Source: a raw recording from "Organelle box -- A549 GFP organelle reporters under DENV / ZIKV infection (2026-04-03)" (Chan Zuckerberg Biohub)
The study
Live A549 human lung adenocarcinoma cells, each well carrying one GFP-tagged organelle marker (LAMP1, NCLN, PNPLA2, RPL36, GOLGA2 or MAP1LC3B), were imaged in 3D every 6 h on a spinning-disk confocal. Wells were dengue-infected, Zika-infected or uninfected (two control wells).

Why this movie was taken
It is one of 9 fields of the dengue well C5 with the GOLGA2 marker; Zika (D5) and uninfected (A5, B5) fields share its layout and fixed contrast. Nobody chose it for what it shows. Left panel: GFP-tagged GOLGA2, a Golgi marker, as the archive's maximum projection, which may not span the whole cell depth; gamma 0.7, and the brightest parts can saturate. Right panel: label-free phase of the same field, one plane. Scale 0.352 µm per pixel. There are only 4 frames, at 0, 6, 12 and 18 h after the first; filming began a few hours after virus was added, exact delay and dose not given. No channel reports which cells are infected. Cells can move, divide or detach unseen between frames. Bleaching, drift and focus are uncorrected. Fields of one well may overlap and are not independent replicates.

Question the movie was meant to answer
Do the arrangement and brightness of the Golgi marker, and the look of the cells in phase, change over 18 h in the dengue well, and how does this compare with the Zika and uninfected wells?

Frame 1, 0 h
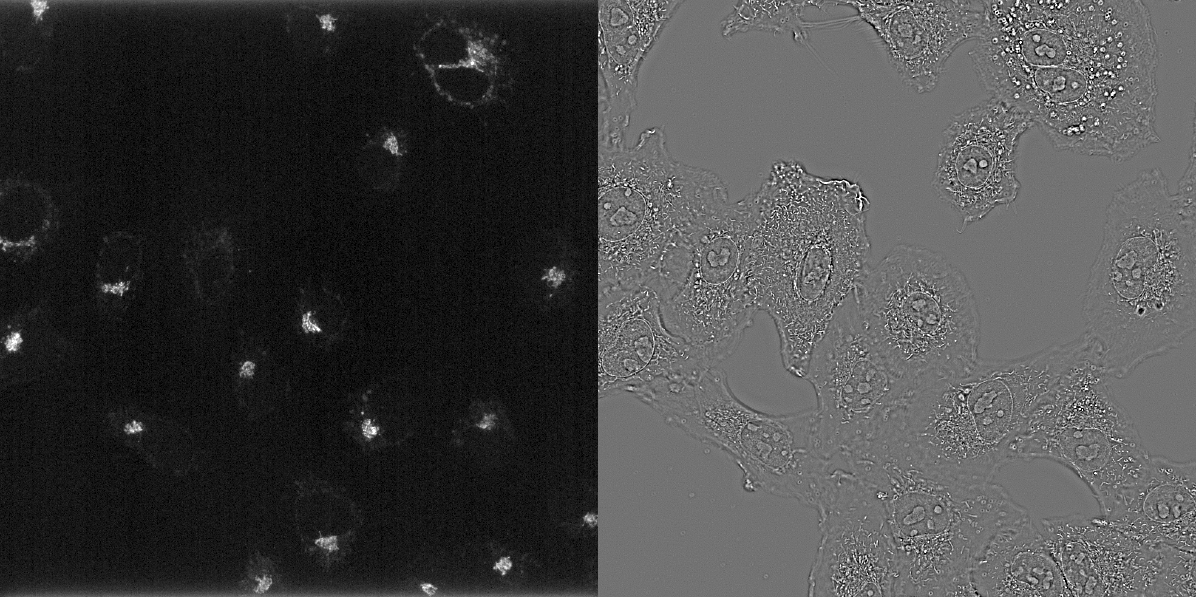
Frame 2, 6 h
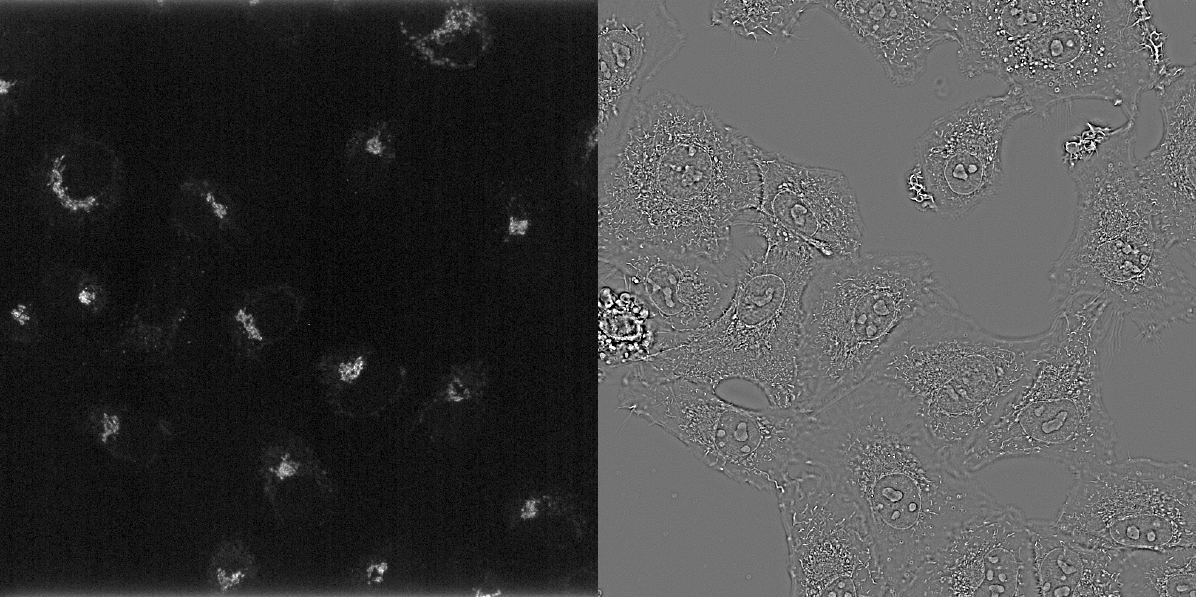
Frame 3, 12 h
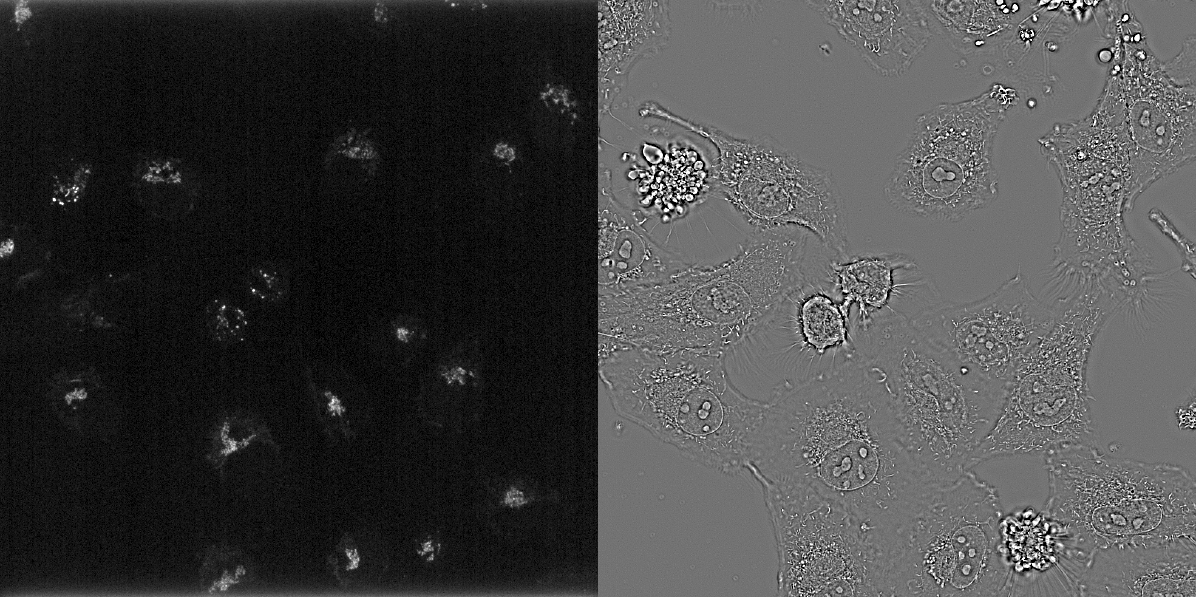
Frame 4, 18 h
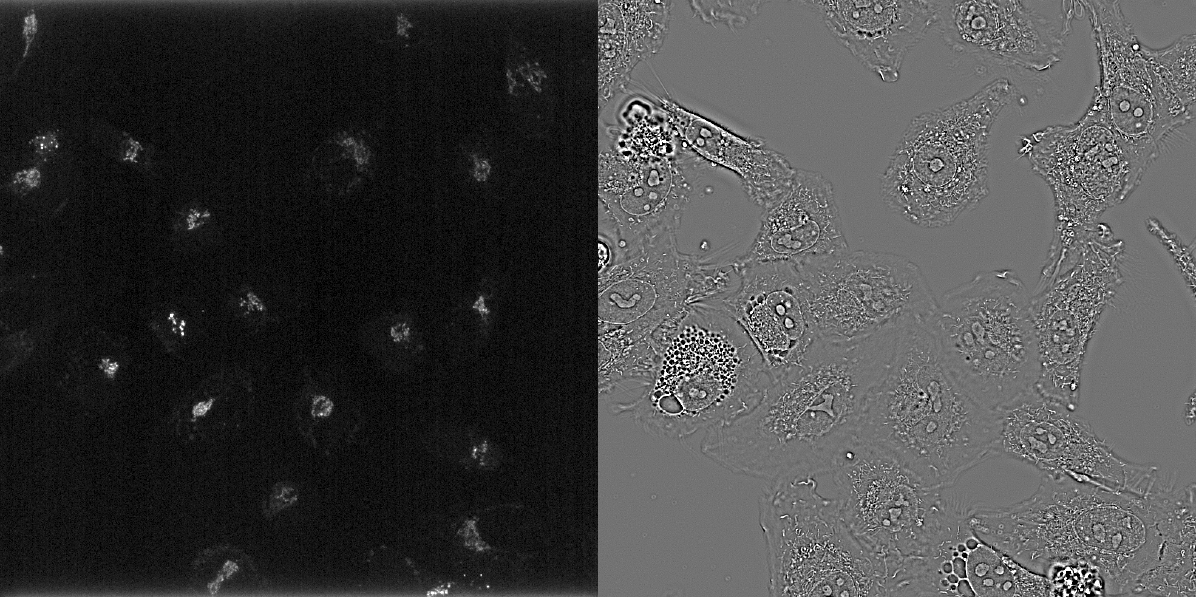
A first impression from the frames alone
Extreme cytoplasmic vacuolation coexists with a compact juxtanuclear Golgi. Frames: at 18 h the cytoplasm is packed with round, phase-dark vacuoles, yet GOLGA2 stays in one compact cluster, tighter than in many non-vacuolated neighbours. Established: ER-derived vacuolation precedes paraptosis-like death in Zika-infected cells, and swollen endolysosomes also give large empty vacuoles. Inference: the vacuolating process spares cis-Golgi organisation, or vacuoles press the ribbon together, so ribbon loosening and vacuolation may be separate responses. Infection of this cell is not shown.

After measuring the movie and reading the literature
Some vacuole-packed cells keep a compact Golgi
In one dengue-exposed well, 5 or 6 of 9 bubble-filled cells measured at 18 hours, depending on the cut-off, still had a Golgi gathered as tightly as in most uninfected cells, and the other 3 or 4 did not.

What could not be tested comes first: whether any cell is infected, what the vacuoles are, whether z-sections agree, and what these cells do after 18 h. The automated count of vacuoles did not separate dengue from control fields once dying cells were masked, but the mask also removed the index cell, so it decides nothing.

The observation itself is real. At 18 h one cell in the dengue field is packed with round, low-density vacuoles of about 1.1-1.4 µm plus one large one, and its GOLGA2 signal is a single body beside the nucleus. Its radius of gyration, 2.1 µm, is the smallest or second smallest of 18 scored in the field. That is the compactness of an ordinary Golgi: uninfected field medians are 2.2-2.6 µm. It stands out partly because neighbours in the dengue well are somewhat looser (non-vacuolated dengue against uninfected, p = 0.01 and 0.0005 at two thresholds; fields pooled, one dengue well, descriptive only).

The pairing repeats in both other dengue fields. Of 9 vacuolated cells measured, 6 or 5 fall within the tighter three quarters of uninfected Golgi, depending on threshold, about the same share as non-vacuolated dengue objects (28 of 49, 25 of 51). The remaining 3 or 4 are looser, and several are in bright pieces, including the index cell's neighbour. A score needing no hand-picking, local dark fraction against Golgi spread, shows no relation. So a compact Golgi is permitted in vacuolated cells, not typical of them. The first reader's idea that the two changes can be separate is compatible with this, but nine cells do not establish independence, and a sequence from compact to broken would look the same.

Compression is not supported. The likely same cell tightened from about 2.6 to 2.1 µm between 12 and 18 h, but it began at 1.9 µm without vacuoles, and vacuolated cells are not tighter overall. By eye, vacuolated cells are plain in all three dengue fields and doubtful in the two controls, unblinded and with one dengue well. The maximum projection beside one phase plane could misassign a Golgi; this is unlikely for the index cell and plausible for DENV_5 250,65.

The nearest opened paper reports the same protein dispersed in dengue- and Zika-infected cells of other types at 48 h (PMC8648732). Zika vacuolation is known; its primary paper could not be opened. What remains new is modest: Golgi shape read in individual vacuolated live A549 cells. Blinded scoring of all nine fields, the z-stack, an infection stain, the NCLN and LAMP1 wells and shorter intervals would decide it.

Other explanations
(a) Stage effect, with compact Golgi early and broken later: about 35%. For: graded morphologies. Untested: no cell followed through both.
(b) Vacuoles press a loosened ribbon together: about 10%. For: Rg falls from about 2.6 to 2.1 µm between 12 and 18 h in the likely same cell. Against: it was 1.9 µm at 0 h without vacuoles; vacuolated cells are not tighter as a group; dark fraction under the Golgi is within chance in 8 of 8 cells at the 5% level.
(c) Overlapping cell: about 5% for the index cell (one nucleus and outline), more likely for DENV_5 250,65. Maximum projection beside a single phase plane could create such an overlap; z-stack unavailable.
(d) Uninfected stressed cell with macropinocytic or endolysosomal vacuoles: cannot be separated.
(e) Focus, saturation or display artefact: under 3% for the co-occurrence (44 saturated px in the frame).

Vacuole excess over controls: raw dark area rises in all dengue fields (20 to 924, 166 to 891, 81 to 780 px) and Zika (186 to 1094), but also in one control (83 to 194), and the other control starts at 182 px. Phase texture grows with time in every field, controls included, and blebbing corpses are counted. With corpses masked, 18 h values are 147-196 px in dengue, 223 in Zika and 141-194 in controls: no difference. With contrast scaling too, 45-67, 0 and 0-22. That mask covers 99% of the index cell, so it fails on a visible case and decides nothing. The excess therefore rests on unblinded viewing.

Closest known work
Nearest opened: PMC8648732: GM130, the same protein as GOLGA2, becomes dispersed in DENV- and ZIKV-infected Vero, BHK-21 and C6/36 cells at 48 h. Same marker and viruses; fixed, other cells, stained for NS1, no mention of vacuoles found, opposite Golgi outcome to this cell. Left as new: Golgi shape read in individual vacuolated A549 cells, live.
PMC6971992 (review, opened): cites Monel et al. 2017 for ER-derived vacuoles and paraptosis-like death with Zika; no Golgi result in the passages read. Monel itself (PMC5470047) was not readable, so whether it shows the Golgi is unchecked.
PMC7508361 (opened): Zika vacuolation in myoblasts; no Golgi morphology in passages read.
PMC9267113 (opened): drug-induced macropinocytic vacuoles in A549; no Golgi hit.
PMC9640912, PMC10754076 (opened): live ER remodelling by flaviviruses; no Golgi-versus-vacuole comparison in passages read.
Abstracts only: PMC8121593, monocyte vacuolation with dengue; PMC9415278, Golgi structure retained around a Legionella vacuole.

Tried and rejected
Vacuolated cells tighter as a group: no. Golgi in a vacuole-poor island: lower dark fraction than the ring in 6 of 8, none beyond the 5th percentile of shifted masks. Automated vacuole excess: inconclusive after corpse masking and contrast scaling. Corrections made on rechecking: DENV_5 576,175 had been judged by eye only because an edge rule left it out; it is now measured (2.5-2.6 µm). DENV_6 463,346 was 3.8 µm in a check at the low threshold because distant faint pieces were joined; inside a 26 px circle centred on its Golgi it is 2.5 µm, but 1.6-1.9 µm at the high threshold, so its class depends on method. The three edge cells could not be measured. Fragment number depends on threshold.

